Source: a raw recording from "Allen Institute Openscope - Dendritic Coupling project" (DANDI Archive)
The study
Awake, head-fixed mice, free to run on a wheel, watched a screen while a two-photon mesoscope imaged two depths of a visual cortical area at once. Mice were habituated to image sequences and natural movies whose patterns were violated in later sessions. The project asks whether coupling between apical dendrites and cell bodies depends on how well visual input matches predictions.

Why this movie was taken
It is one recording of many, not chosen for what it shows; here movies play in the habitual forward direction. Male mouse 656228 (Cux2-CreERT2;Camk2a-tTA;Ai93, 97 days old), posteromedial visual area. GCaMP6f in layer 2/3 pyramidal neurons brightens as calcium rises with activity. Left: nominal 50 µm, aimed at apical dendrites (may include upper somata). Right: nominal 152 µm, aimed at cell bodies. Bright cells can ghost between panels. Acquired at 9.5 Hz, motion-corrected and denoised by the authors, 3 raw frames averaged per frame; 160 frames, 0 to 50.12 s. Contrast is fixed, set separately per panel; scale not recorded. Movies: 0.8-9.8 s ('Touch of Evil'), 10.8-19.8 ('flower'), 20.8-29.8 and 30.8-39.8 ('Touch of Evil'), 40.8-49.8 ('worms'), with 1 s blanks between. Running speed (2.5 s means) is 0 except 4 then 1 cm/s over 25-30 s, and 4 cm/s at 40-42.5 s.

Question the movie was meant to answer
How does activity in each plane vary over time, during movies, blanks and running, and do the two planes change together?

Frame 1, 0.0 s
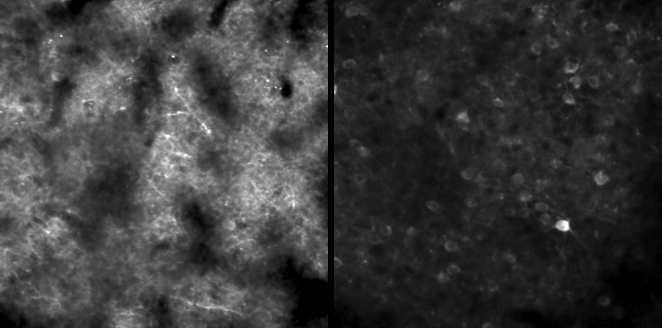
Layer 2/3 pyramidal neurons in this higher visual area collect local and feedforward input mainly on dendrites near the soma, while their apical tufts, in and near layer 1, receive much of the feedback from other areas. Spikes starting near the soma can travel back into the tuft, and tuft depolarization can in turn promote firing, so the two compartments may be active together or separately. GCaMP6f reports the calcium that enters with this activity, rising quickly and decaying over a few hundred milliseconds or more. The recording tests whether familiar movies, blanks and running engage both depths together.

The mouse is now still, just under a second before the first movie. The superficial neuropil is a dense felt of fine processes, interrupted by blood vessels and their shadows, with a few dendrite segments standing out; these could be active or simply well filled with indicator. In the deeper plane, most visible somata are dim rings because GCaMP stays out of the nucleus, consistent with low calcium. One soma is bright throughout and shows a thin process; it may be firing, or it may be overloaded with indicator that has entered its nucleus. Only change over time can separate these. The panels' brightness cannot be compared directly, since each is scaled separately.

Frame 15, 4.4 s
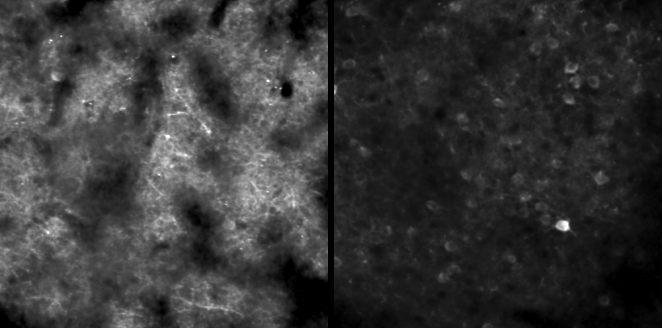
Movie onset does not recruit either depth as a whole: the superficial felt and most deeper somata stay near their pre-movie level about 3.6 s into "Touch of Evil", while a few structures carry brief signals. Layer 2/3 pyramidal cells typically fire sparsely, so a familiar clip seen at rest probably engages only small subsets at any moment.

In the superficial plane, a compact rounded structure beside a vessel shadow flares at 3.8 s and has largely faded by 4.4 s, as expected when a short burst lets calcium in and it is then cleared. It could be an upper soma or a thick dendrite. In the deeper plane, one soma that was bright before the movie had dimmed by 0.6 s, before onset, and brightens weakly again around 3.8 s. The near-coincidence does not show that the two belong to one cell.

The brightest soma remains steadily bright, favouring indicator overload, though display saturation could hide changes.

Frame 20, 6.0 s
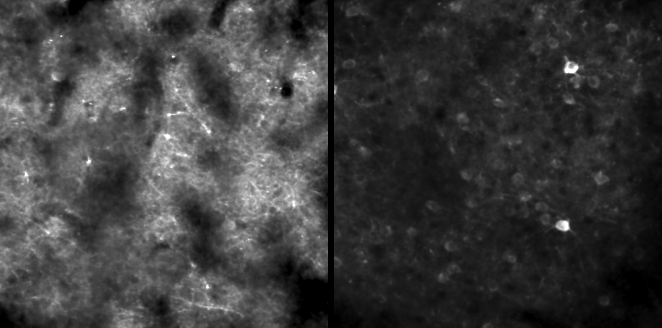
About 5 s into the clip, with the mouse still at rest, a sparse set of neurons becomes active at both depths almost together. In the deeper plane, one soma in the upper cluster begins to brighten at 5.7 s and is intense by 6.0 s, while its close neighbours stay dim. This fast rise is what a burst of spikes would produce, and it suggests cell-specific drive rather than local synchrony.

In the superficial plane, a small branched spot beside a shadow lights at 5.7 s. By 6.0 s it is joined by another to its left, two lower spots, two tiny ones higher in the felt and a fine textured patch near the round vessel. These are probably dendrite branch points or tuft segments, driven by back-propagating spikes or local input. They are widely scattered, so several cells are likely involved, and frame timing cannot show which compartment led. A faint superficial glow directly matching the active soma's position is probably its ghost.

The felt itself also brightens by several per cent, with a smaller rise in the deeper neuropil, so many fine processes probably share weakly in this moment although only a few stand out.

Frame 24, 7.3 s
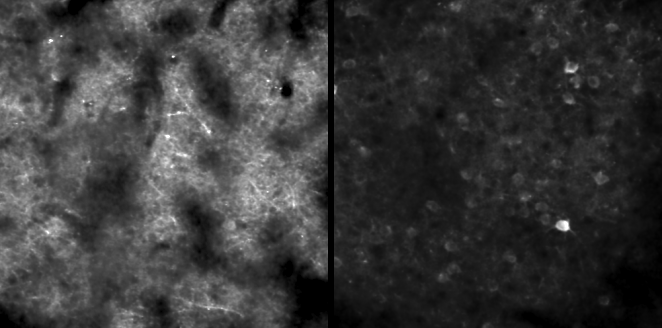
The small group of cells active at 6.0 s is now falling quiet while "Touch of Evil" is still playing and the mouse is still at rest, so neither compartment shows a sustained response to the clip. In the deeper plane, the active soma stays intense through 6.3 s, then dims steadily to a moderate ring by 7.3 s. A smooth decay of about a second fits a burst that has ended, with calcium being cleared and released from GCaMP6f. Its nucleus stays dark, as expected for a healthy cell, and its neighbours remain dim.

The superficial signals end at different times: the branched spot beside the shadow is nearly gone by 6.6 s, while the one to its left lasts to about 6.6 s and then fades. Thin dendrites often clear calcium faster than somata, but these processes may belong to different cells with different spike timing. At 7.3 s, a separate tiny spot at the upper left brightens with no obvious somatic partner, perhaps a local dendritic event or the tuft of a cell outside the deeper plane.

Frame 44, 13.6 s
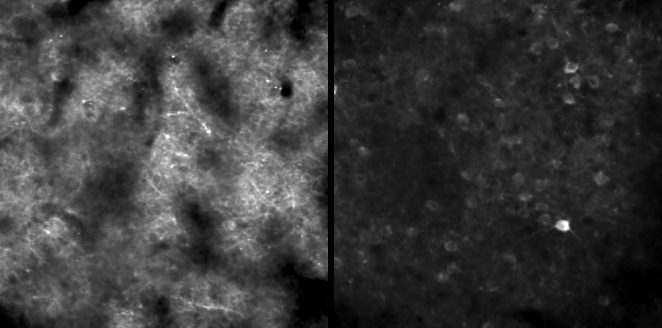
Neither the end of "Touch of Evil", the blank nor the start of "flower" shifts either depth as a whole in the still mouse; small, changing sets of neurons take turns instead. Late in the first clip, at 9.5 s, a beaded process beside the round superficial vessel lights along several points, together with a compact spot lower in the felt. The same two sites also brightened together at 0.6 s, just before the first clip, so they probably belong to one cell or share input, and the films need not be what drives them. The shared brightening along the process suggests calcium entering a stretch of dendrite, from back-propagating spikes or local synaptic drive. In the deeper plane, the angular soma at the right is also brighter then, but it did not join at 0.6 s, so nothing ties it to that dendrite. By the blank at 10.4 s the soma and process have faded substantially, while the compact spot loses only about half its signal and lingers into "flower". This mixed decay fits calcium clearance rather than a response to the blank.

About half a second into "flower", the deeper soma that was bright before the first movie and again at 3.8 s brightens modestly and is dimmer by 12.6 s, without an obvious superficial partner. A new superficial spot appears at 12.6 s and weakens by 13.6 s. The upper-cluster soma active at 6.0 s settles to a dimmer ring before a slight new rise at 13.6 s.

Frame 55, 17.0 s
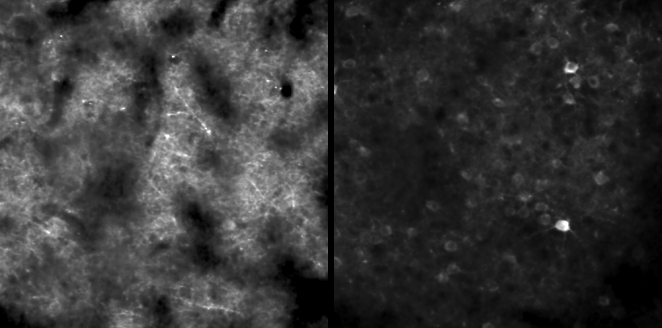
The upper-cluster neuron that fired strongly during "Touch of Evil" fires twice during "flower", while most of the population stays quiet and the mouse is still at rest. Its soma flares moderately at 13.9 s, dims to a weak ring by about 15 s, then flares more strongly at 16.4 s around a still darker nucleus. A second soma, well to its left and already active at 3.8 and 11.3 s, brightens with the later flare only, while the first cell's close neighbours do not. Shared input could explain this pairing, but one coincidence may be chance.

By 17.0 s the second soma is near its earlier level, whereas the first remains a bright ring, probably because a larger burst let in more calcium that takes longer to clear. Its activity in both clips argues against strict selectivity for one movie. Both strong flares came a little over 5 s after clip onset, which may be coincidence.

The superficial plane joins only weakly. One of the lower spots that lit at 6.0 s climbs from 15.4 s to a peak at 16.1 s, and a beaded process between two vessel shadows brightens briefly at 16.4 s. The other spots seen at 6.0 s stay almost dark although the soma flares nearly as strongly, so most of them are unlikely to be simple read-outs of this cell's spikes. The long superficial processes remain steadily bright, which favours good indicator filling over ongoing activity.

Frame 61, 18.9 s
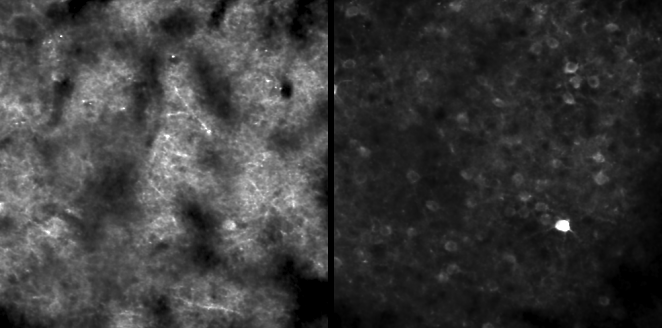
About 7 s into "flower", with the mouse still at rest, a superficial dendritic arbor fires as a unit. Several branches around a bright structure at the field's edge light together at 18.0 s, stay bright at 18.3 s, and are mostly dark by 18.6 s. Their arrangement suggests one neuron whose soma or trunk lies at the edge, so calcium probably entered many branches at once, through back-propagating spikes or a widespread dendritic spike. No deeper soma flares at 18.0 s, but the parent cell may lie outside the field or be an upper-layer cell.

In the deeper plane, the upper-cluster soma keeps dimming. The brightest soma instead intensifies from about 18.3 s to 18.9 s, and its probable superficial ghost brightens too, which makes a real calcium rise likely. My earlier reading of it as steadily bright and simply overloaded was therefore too strong: it may be well filled yet still active. Another soma to its upper right brightens modestly at 18.9 s.

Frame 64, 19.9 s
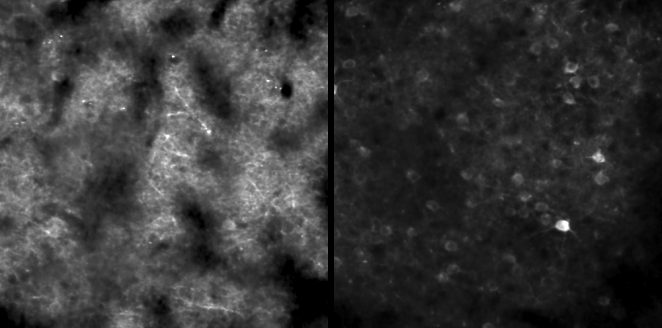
In the last second of "flower", two deeper neurons go in opposite directions while the mouse stays still, so activity passes between individual cells rather than moving the whole layer. The soma to the upper right of the brightest cell, only modestly bright at 18.9 s, climbs through 19.2 and 19.5 s and stays high at 19.9 s, its short processes now clearer. GCaMP6f rises much faster than this after a single burst, so the cell probably fired repeatedly, with calcium adding up. The rise began before the clip ended at 19.8 s, which rules out a response to the blank. The soma just below it barely changes, arguing against a shared local signal.

The brightest soma meanwhile dims slowly, and its matching superficial spot fades in step. This supports both a real calcium transient in the cell and the ghost reading of that spot.

The superficial felt and its long dendrites show no comparable rise, so this somatic activity has no visible tuft partner.

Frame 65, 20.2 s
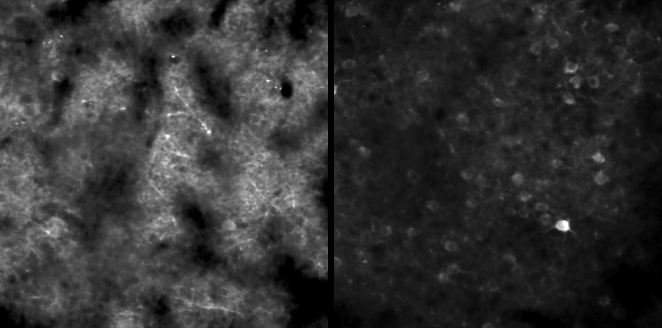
The neuron to the upper right of the brightest cell has probably stopped its run of firing. Its soma drops within about 0.3 s from intense to a moderate ring, and its short processes fade with it, while the cell just below barely changes. A rise spread over several frames followed by this quicker fall fits repeated spikes holding calcium up until firing ended, after which clearance and GCaMP6f's own decay took over. A faint soma at mid-depth of the deeper field, to the left, also dims, whereas one level with the cell just below the first stays up.

The superficial felt dims at the same moment. About 0.4 s into the blank it has lost roughly a tenth or more of its brightness across the field, and the deeper neuropil about half as much, the largest shared change so far. Steady bright points fall by a similar absolute amount rather than in proportion to their brightness, so a drop in calcium across many fine axons and dendrites fits better than a dip in illumination, though a brief optical change is not excluded.

Both declines follow the end of visual drive at 19.8 s, which could have caused them. However, the first blank brought no such dip, and a burst ending on its own would look the same. The brightest soma stays high.

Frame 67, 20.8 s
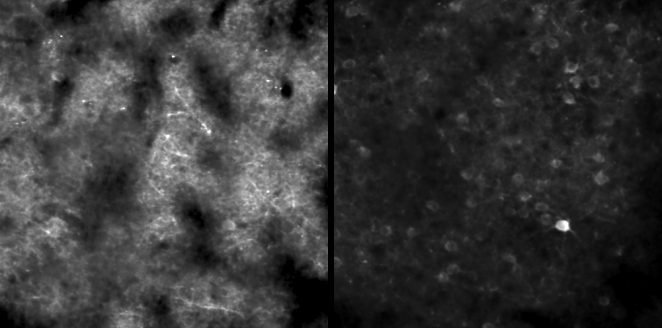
The deeper population settles during the blank, as the last two visibly active ordinary neurons lose their calcium signal. The soma to the upper right of the brightest cell falls from a moderate ring to a dim one by 20.5 s and stays low at 20.8 s, which supports the reading that its firing has stopped and calcium is being cleared. A second soma to its left, level with the cell just below it, holds its signal until 20.2 s and is quiet by 20.5 s. Two cells declining within the same blank fits loss of visual drive slightly better than one did, but bursts ending independently remain possible. The brightest soma stays high, so the quieting is not universal.

The superficial felt does the opposite: still low at 20.5 s, it has recovered most of its brightness by 20.8 s, around the return of "Touch of Evil". Its dip was therefore brief, and part of the recovery came before the new clip, so it cannot simply track whether a film is on the screen. One tiny spot beside a thin dendrite in the lower right of the felt, the same site that lit at 12.6 s, emerges again by 20.8 s, perhaps calcium entering a single tuft segment or spine cluster. "Touch of Evil" is only just restarting, too soon to judge any response.

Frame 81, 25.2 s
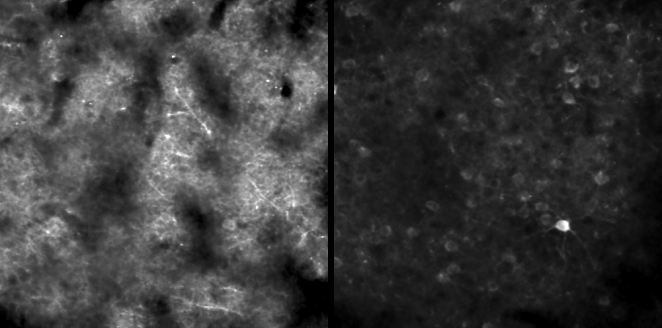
As "Touch of Evil" restarts, the still mouse keeps most of both depths quiet while single sites take turns. The superficial spot that emerged in the blank peaks near 21.1 s, fades, then peaks higher at 22.4 s and is gone by 24.0 s. Having also lit at 12.9 s, it probably marks one dendritic site with repeated input, or an axonal bouton, since these cells' axons also carry GCaMP. In the deeper plane a lower-left soma brightens at 22.4 s, one near the upper cluster at 23.3 s and one left of centre at 24.6 s, in sequence rather than together.

By 25.2 s, as the wheel record enters its running period, both depths change together. The felt brightens by several per cent, beaded superficial processes appear at the lower right and left margins, and the brightest neuron faintly reveals several radiating dendrites. Vessel shadows and quiet somata keep their places and texture, and the deeper somata that dim are the ones just seen to flare, so calcium entry explains this better than a depth shift, although a very small one remains possible. Running-linked arousal depolarizes primary visual cortex at running onset but hyperpolarizes at least one secondary visual area [PMC5883328], so its effect in this area cannot be assumed. Nothing here links a particular dendrite to a soma.

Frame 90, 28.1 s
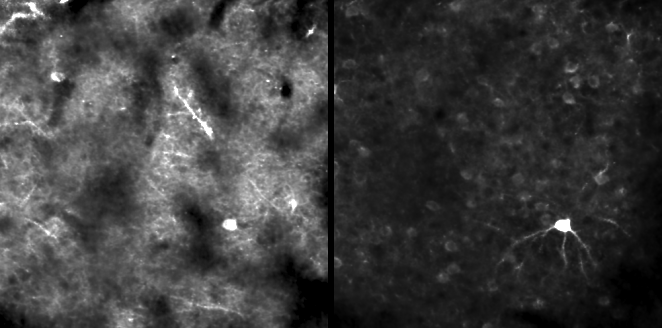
A coordinated burst now recruits scattered structures at both depths, the clearest joint event so far, while most deeper somata hold steady and the felt is only several per cent brighter than before running. The brightest neuron starts first: its soma begins to brighten by about 27.1 s. By 27.7 s, a rounded superficial body beside a vessel shadow, probably an upper soma, and a dendrite at the left margin light up, with a deeper process near the upper right edge and, more weakly, a soma cut by the lower-left edge. By 28.1 s, the long superficial dendrite flares along its length with knobby protrusions, probably spines, and thick branches brighten at the upper-left edge. In that same frame, the brightest deeper neuron floods its radiating dendrites. Its matching superficial blob is most likely its ghost, not a partner.

Vessel shadows and neighbouring somata stay put, so calcium entry explains this better than a depth shift, probably through back-propagating spikes and perhaps dendritic spikes. The long dendrite was therefore well filled but largely silent before. It could be this neuron's tuft, but no connection is visible. The first rise falls at the end of the 2.5 s averaging about 4 cm/s, and the peak comes after the wheel slows to about 1 cm/s. Running, the arousal that outlasts it, movie content or spontaneous synchrony could each be responsible.

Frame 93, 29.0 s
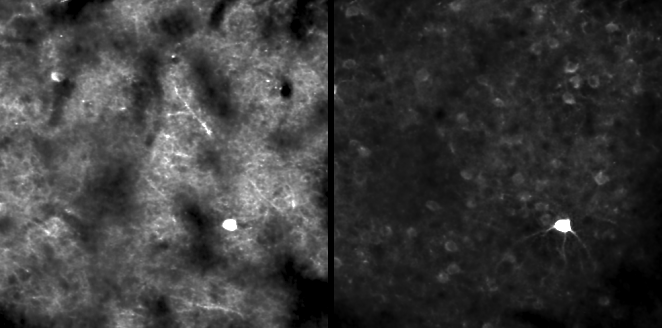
The joint burst peaks and then collapses within about half a second while "Touch of Evil" is still playing, so neither depth holds a sustained response to the clip. The participating dendrites do not peak together. The left-margin dendrite active since 27.7 s has largely faded by 28.4 s, and the upper-left branches are already past their 28.1 s peak, just as the margin arbor that fired at 18.0 s reaches its brightest: its two main branches and the body at the edge light together again. The long dendrite is strongest at 28.1-28.4 s, then shrinks to a thin line by 29.0 s. This staggering suggests several cells firing in close succession rather than one network-wide pulse.

In the deeper plane, the brightest neuron's dendrites peak at 28.4 s and drop by 28.7 s, in step with the long superficial dendrite. That fits a shared cell or shared drive, but does not choose between them. A process beside the angular soma lights and fades on the same schedule. It lines up with a lit fragment leading back to the brightest neuron, and the angular soma itself barely changes, so it is probably that neuron's dendrite. Calcium clearance probably explains the decline; the brightest soma is too saturated to show whether it follows its dendrites.

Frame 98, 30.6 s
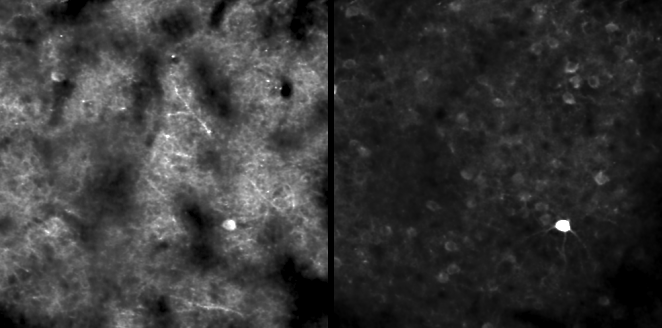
The cells recruited in the joint burst return toward rest across the end of "Touch of Evil". The brightest neuron's soma is still too saturated to read, but its superficial ghost is dimmer and shows that calcium is falling: solidly bright until about 29.6 s, it shrinks and dims by 30.6 s while the radiating dendrites thin. The superficial long dendrite is already back to its steady thin line. The soma thus appears to recover more slowly than the dendrites, as expected when a large cell body clears calcium less quickly than thin processes. The probable upper soma beside the vessel shadow also fades, and a short process at the right of the felt weakens.

One deeper cell breaks the trend: the angular soma at the right brightens by 29.6 s and is dimmer by 29.9 s, with no clear superficial partner. It fired before the blank, so this is not an offset response. Because most declines began before 29.8 s, the blank did not cause them. The mouse slowing to rest may contribute, but burst decay is sufficient.

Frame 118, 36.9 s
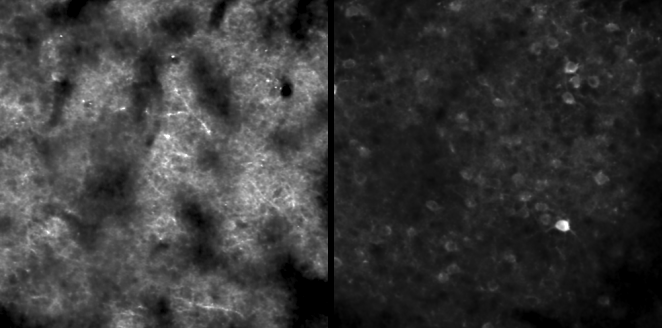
A second coordinated event and a repeating ensemble appear in the resting mouse as "Touch of Evil" plays again. At 34.0-34.4 s, the probable upper soma beside the vessel shadow flares, a long process and several shorter ones low in the superficial felt light along their lengths, and the deeper upper-cluster soma flares with them, along with the deeper process at the upper right edge. Most superficial processes are dark again by 35.0 s, while the body fades more slowly. The felt does not rise, so a limited set of cells is involved.

At 35.6-35.9 s the upper-cluster soma flares again, this time with small superficial spots at four of the places that lit at 6.0 s, including the branched spot and the one to its left. Those four were silent or weak at every other time so far, even at this soma's strong 16.4 s flare and at 34.4 s, so they are unlikely to be only its dendrites. Both episodes fall about 5 s into the same film, which favours drive by its content. However, the showing at 20.8 s evoked neither the spots nor the soma, perhaps because running or another internal state intervened, and the soma also fired at a similar latency in "flower".

Meanwhile the brightest neuron slowly clears calcium: its dendrites thin and its ghost is essentially gone by 33.7 s. That recovery lasts seconds, slow for GCaMP6f, and fits a large load, heavy indicator buffering or lingering spikes.

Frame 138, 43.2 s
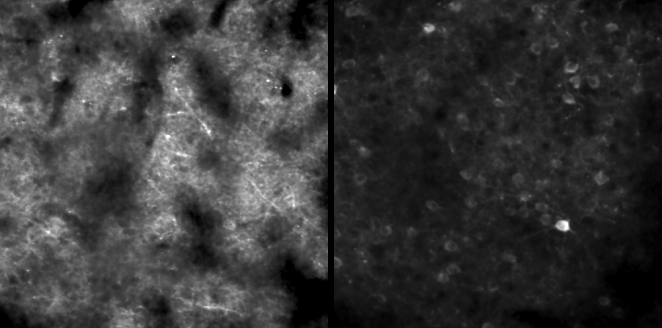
One deeper neuron fires strongly around the start of "worms" and the return of running, while most of the population stays quiet. Its upper-left soma is barely visible at 40.0 s, modestly bright with fine processes by 41.0 s, intense at 41.9-42.6 s and dimmer at 43.2 s. This course suggests repeated spikes followed by calcium clearance. A round superficial spot at the matching position comes and goes with it, probably a ghost. Two somata at the left edge brighten more weakly at 40.3-40.7 s and 41.0-41.6 s. The new clip and running overlap, so neither can be singled out as the drive. The brightest neuron's dendrites do not flood again and the felt does not brighten, which weakens running alone as the explanation for the earlier joint burst.

Before this, the upper-cluster soma's close neighbour brightens at 37.8 s and settles by 39.1 s, so adjacent cells fire at different times. In the superficial plane, the lower branch of the margin arbor that fired at 18.0 and 28.4 s lights weakly along its length at 40.0 s, just into the blank, with the body at the edge, while the upper branch stays mostly dark. It is quiet by 40.3-40.7 s. A smaller, partly branch-restricted event fits fewer spikes, or local input to that branch. A deeper soma near the left edge brightens one frame later, a loose match that does not show a link.

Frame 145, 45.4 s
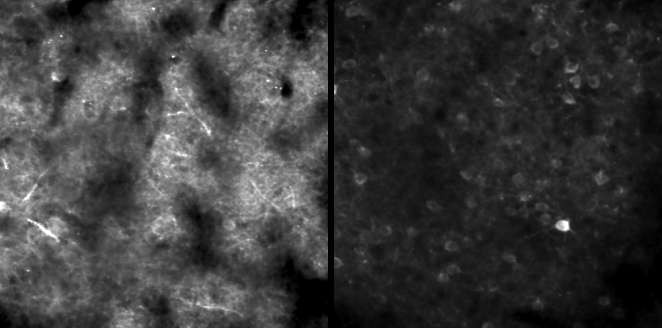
A superficial dendritic arbor fires as a unit about 4 s into "worms", after the mouse has returned to rest. Its branches are dark at 44.8 s, but by 45.1 s several light together, pointing toward a rounded body at the left margin, and they are brighter by 45.4 s. The branches and body are the ones that lit together at 18.0 and 28.4 s, and partly at 40.0 s. Repeating the same shape supports one neuron whose dendrites share calcium events, and its firing in three different films, at rest and just after running, argues against one stimulus as the cause. The body, probably an upper soma or thick trunk, brightens more clearly in the later frame. Thin dendrites gain calcium concentration faster for their volume, so this lag does not show that the dendrites led. Back-propagating spikes or a widespread dendritic spike could each produce the event.

A deeper soma near the left edge brightens modestly over the same frames, starting slightly earlier. It lies near the arbor, but it was silent when the arbor fired at 18.0 and 28.4 s, so it is a weak candidate partner and shared drive would look the same. Another deeper soma, low in the field, brightens briefly at 45.1 s and did so at 28.1 s, but not at 18.0 s.

The neuron that fired at 42.2 s has nearly faded by 44.8 s, as calcium is cleared. Most somata stay quiet.

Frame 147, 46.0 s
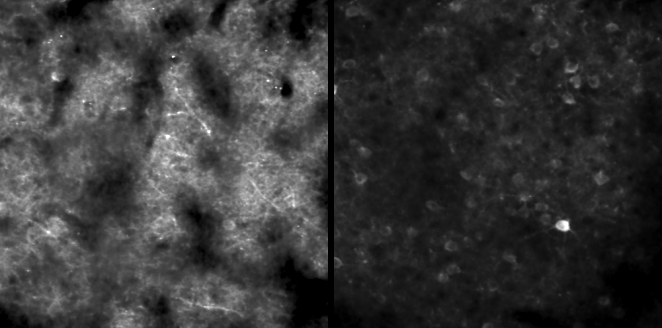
The superficial arbor's event ends as a unit. Its two main branches, the short segment above them and the rounded body at the margin all dim sharply by 45.7 s and have largely sunk into the felt by 46.0 s, while "worms" continues and the mouse rests. The shared decline, like the shared rise, favours one neuron whose branches received calcium together. Losing most of the signal within about 0.6 s fits a short burst followed by clearance and GCaMP6f's own decay, not sustained drive by the clip.

The body falls more slowly than its branches: at 46.0 s it keeps about a quarter of its rise while they keep less. It also outlasted them at 18.6 s. A larger volume that clears calcium more slowly would do this, so the body could be an upper soma or a thick trunk. A small spot persists on the lower branch, as it does when the arbor is silent, so it is probably a wider or better-filled point rather than lingering activity.

The deeper soma near the left edge dips at 45.7 s but is bright again at 46.0 s, just as the arbor goes dark, so its candidate partnership gains no support, although slower somatic clearance could hide a link. The other deeper cells hold steady.

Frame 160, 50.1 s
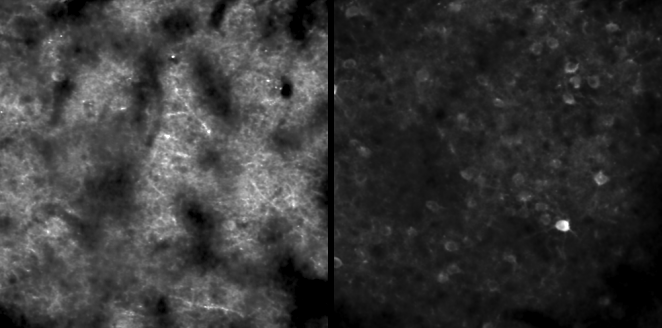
Deeper neurons fire one after another late in "worms", with the mouse at rest, and a separate pair of superficial dendrites flares strongly without them. The deeper soma near the left edge flares from 46.3 s to 46.7 s and is dim by 47.3 s. It peaks after the superficial arbor went dark, which weakens their candidate partnership.

By 47.3 s a soma cut by the lower-left edge is intense, with calcium extending along a thin dendrite. The dendrite is fainter by 47.9 s while the soma stays bright, as expected if thin processes clear calcium faster. The matching superficial spot is probably its ghost, but a short superficial process nearby also brightens and could be its dendrite or another cell's.

Superficial branches at the upper-left edge and a process near the upper right light at 47.9 s, peak together at 48.2 s and are nearly dark by 49.2 s. The same two sites flared together at 28.1 s. Their distance apart suggests two cells with shared input, though one widely branching tuft is possible. No deeper soma peaks with them.

The angular soma at the right flares at 49.5 s, before "worms" ends, and dims by 50.1 s. It also fired near 9.5 and 29.6 s, each about 8.7 s into a clip, but stayed quiet at that point in "flower" and in the third "Touch of Evil". Timing within a clip is therefore not enough to make it fire, and three occurrences may be chance.

